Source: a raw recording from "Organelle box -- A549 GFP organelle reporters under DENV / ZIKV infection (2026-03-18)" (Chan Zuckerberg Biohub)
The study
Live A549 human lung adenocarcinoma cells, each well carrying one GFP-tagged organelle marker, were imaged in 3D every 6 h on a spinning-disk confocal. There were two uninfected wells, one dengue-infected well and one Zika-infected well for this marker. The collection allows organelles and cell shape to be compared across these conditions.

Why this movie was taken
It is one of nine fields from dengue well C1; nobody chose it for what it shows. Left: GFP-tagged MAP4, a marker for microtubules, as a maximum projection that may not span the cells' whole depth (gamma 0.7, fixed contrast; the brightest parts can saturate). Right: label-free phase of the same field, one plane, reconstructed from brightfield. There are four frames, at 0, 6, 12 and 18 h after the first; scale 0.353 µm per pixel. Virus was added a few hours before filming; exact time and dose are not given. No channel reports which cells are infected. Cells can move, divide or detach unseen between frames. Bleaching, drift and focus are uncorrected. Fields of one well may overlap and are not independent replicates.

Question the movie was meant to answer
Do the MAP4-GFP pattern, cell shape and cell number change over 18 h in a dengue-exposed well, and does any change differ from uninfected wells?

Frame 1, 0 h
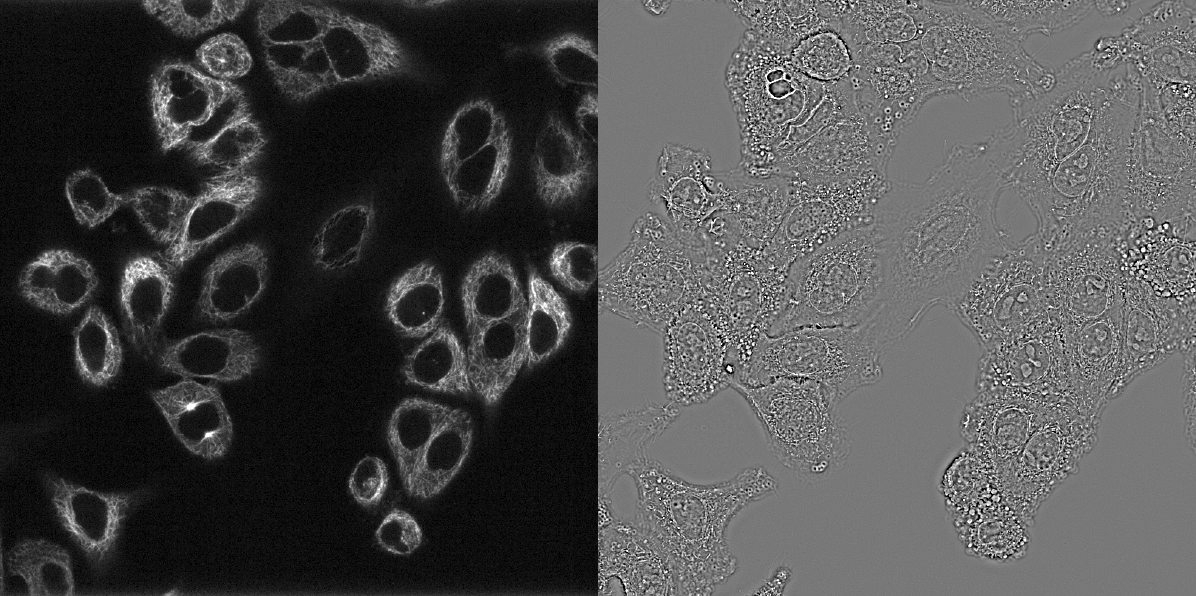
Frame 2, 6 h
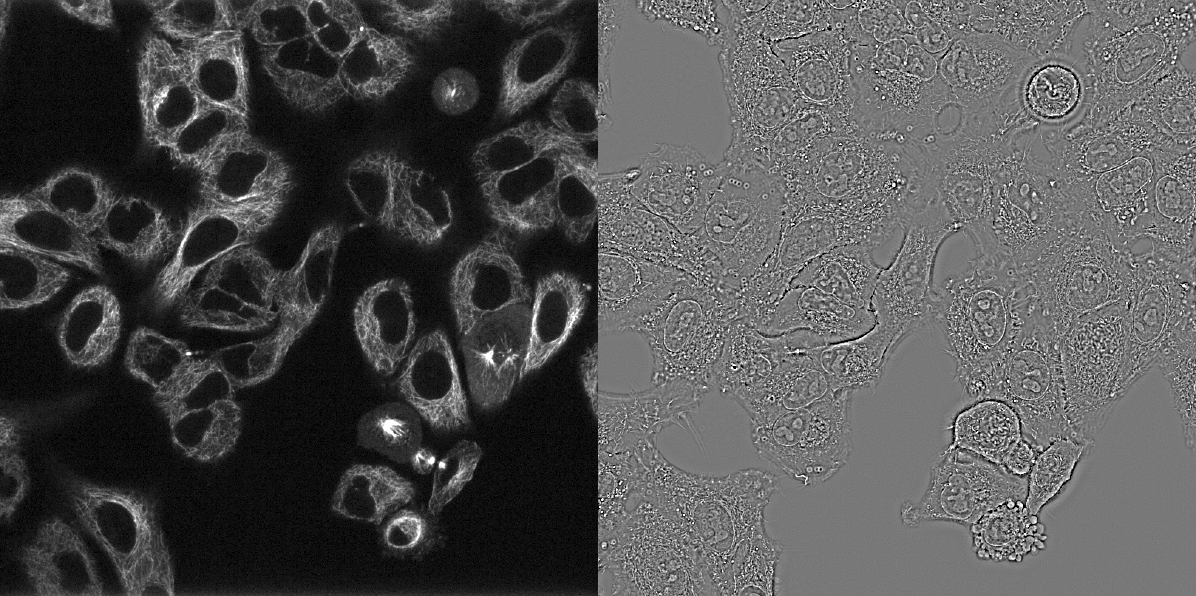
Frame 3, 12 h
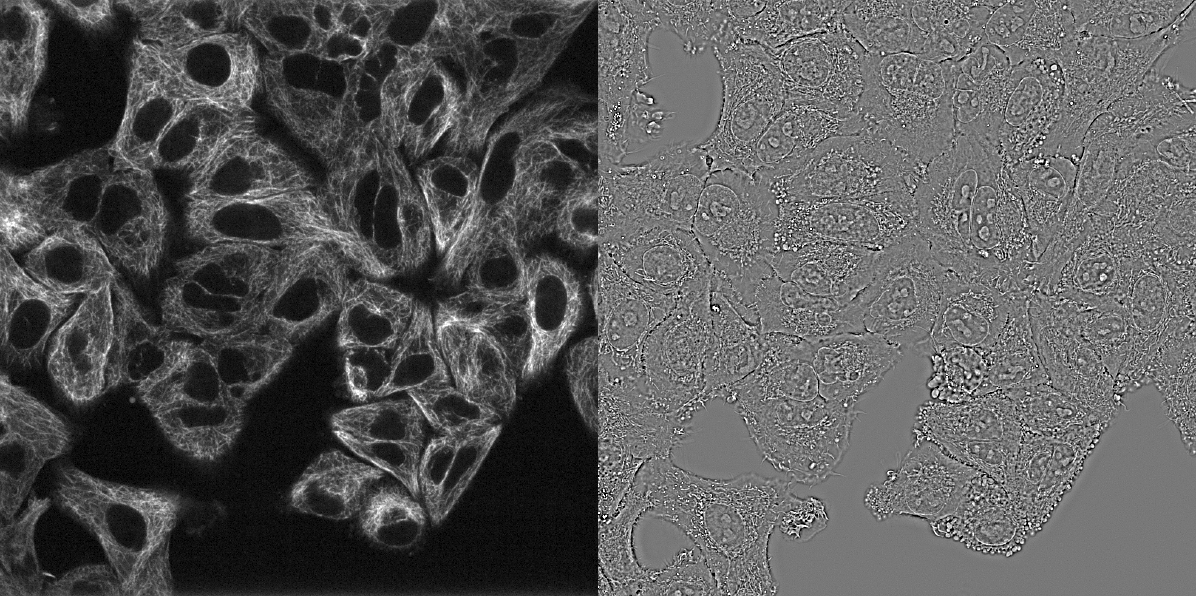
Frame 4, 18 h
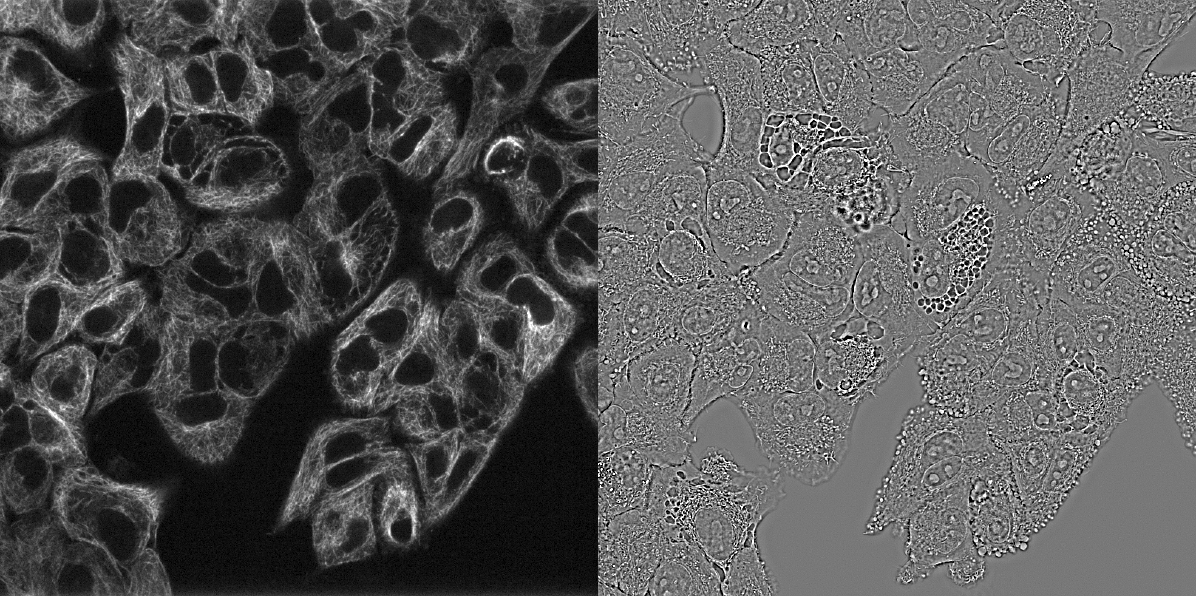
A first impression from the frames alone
Foamy vacuolation appears within one 6 h interval in a scattered minority of cells. Seen: at 18 h phase shows packed clear-walled compartments in at least four cells, with no comparable clusters at 12 h. Many adjacent neighbours look normal. The affected cells are partly adjacent and partly far apart, so one local insult fits poorly and a cell-by-cell state fits better. Known: swollen ER vacuoles are described in Zika-infected cells. Inference: late infection of a few cells, macropinocytosis, endosome swelling or stress could all produce this. Notes record that two uninfected fields lacked packed clusters, but so did two other fields of this dengue well, so dengue is not demonstrated.

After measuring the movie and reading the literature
Sudden bubble-filled cells in a dengue-exposed culture
By 18 hours of filming, three cells in one dengue-exposed field were strongly filled with fluid-like bubbles and about four more had a few, while two sparser uninfected fields showed none; nothing in the film shows which cells were infected or what the bubbles are.

No test in this film can say which cells are infected or which compartment swells, and no uninfected field opened was as crowded as this one. Within those limits, a real change is present. At 18 h in this dengue-exposed field three cells are strongly vacuolated, two with unmistakable packed foam, and about four more have a few vacuoles (by eye, not blind, total cells not counted).

A detector of enclosed dark compartments found 7, 0, 10 and 45 over the four frames, and 0, 0, 0 and 29 in clusters. At a stricter threshold clusters vanish, though totals still rise (3, 0, 2, 13). An earlier detector gave almost the same total for the dengue and Zika fields at 18 h (18 and 17). One cell already has about three large vacuoles at 0 h, so dense foam, not vacuolation, is what is new.

MAP4 signal is dimmer in the compartments than on their walls, and control cytoplasm shows no such difference. In the projection, microtubules appear to run between the vacuoles. The foam is therefore not a reconstruction artefact. Its abruptness is less secure: phase shows one plane, and sharpness rose with time. The 12 h GFP projection shows no similar holes in the same places, which helps but does not settle it.

Does it follow the virus? Foam is absent from 2 of 2 uninfected fields, but these are sparser. It is also nearly absent from the second dengue field, of similar cover, where one edge cell is weakly affected. One Zika field shows dark crescents around nuclei in roughly six or more cells at 18 h, some of which could be cell-in-cell structures or gaps; the other is blurred. With one well per virus, dengue as cause is not shown.

I favour, at about 45%, late swelling of the ER or a related compartment in a few advanced infected cells. Virus-independent stress (about 25%) and endosomal swelling (about 20%) remain live. All three are inference.

The record reports nothing of this and has no paper. The nearest paper opened is the review PMC6971992 on Zika's ER-derived vacuoles; the 2017 study behind it could not be opened. Dengue-linked vacuoles are reported in blood cells (PMC8121593). What is left as possibly new is only the A549 dengue setting and the foam form. The useful next step is blind scoring of all fields at matched crowding, with viral antigen, ER and endosome markers.

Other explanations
1. Stress or spontaneous vacuolation in crowded cells, unrelated to virus: about 25%. For: DENV_5 is the densest field opened; a vacuolated cell at 0 h. Against: DENV_8 has similar cover (0.86) and almost none; sparser ZIKV_3 has many perinuclear spaces.
2. Endosome or macropinosome swelling (methuosis-like), virus-triggered or not: about 20%. For: round-to-polygonal, phase-dark compartments of 2-3 µm; A549 carries mutant K-Ras and can vacuolate this way under a drug (abstract). Against: nothing specific; not testable here.
3. Cell-in-cell engulfment or gaps between cells: below 5% for foam, perhaps 20-30% for some ring and crescent cells in DENV_5 and ZIKV_3, where MAP4 shows nested rims.
4. Focus, reconstruction, projection or display artefact: below 2% for the 18 h foam (sharp neighbours, GFP agreement); larger, not quantified, for the abruptness of onset (single phase plane).
5. Lipid droplets: unlikely, since interiors are dark while droplets should look bright in this rendering (inference).

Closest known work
NEAREST OPENED: PMC6971992 (passages), review: Zika causes extensive ER-derived cytoplasmic vacuoles and paraptosis-like death, citing Monel 2017. Same: large vacuoles in time-lapse. Differs: Zika, known infection, ER origin tested. Left as new: only the dengue-exposed A549 setting and the foam form, with infection undemonstrated.
Monel et al. 2017, PMC5470047: tried, not in the open collection, not read.
PMC7508361 (opened, passages): Zika-infected human myoblasts, strong vacuolation at 48 h, caspase-independent. Differs: virus, cell type.
PMC8121593 (opened, passages): dengue coculture of blood, vacuolated mononuclear cells 82.5% v 24.1% mock at 24 h, linked to TNF-alpha. Same: dengue and vacuoles near one day. Differs: blood cells, no virion release.
PMC9640912 (opened, one passage): live ER expansion in dengue-infected cells; searches for 'vacuol', 'dilat', 'A549' gave no passages.
PMC9267113 (abstract only): drug-induced methuosis in A549; no virus.
PMC10754076 (abstract only): perinuclear ER clustering by flaviviruses; not clear vacuoles.

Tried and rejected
The first detector was too strict about dark interiors and missed most visible vacuoles; it gave DENV_5 18 and ZIKV_3 17 at 18 h. It was replaced after seeing that result by the enclosed-compartment detector, which favours foam and misses crescents, so it was not a pre-planned test. ZIKV_0 was rejected as a negative because its sharpness falls from 10.8 to about 4 after 0 h. A folder other3 was in the sandbox though I had not opened it; view_frames refused it and I did not analyse it, as my five openings were used. An earlier claim that onset is under 6 h and 'all-or-little' was dropped: weak cells exist and only one phase plane is seen. Infected-cell counts, vacuole identity and cell fate could not be tested.

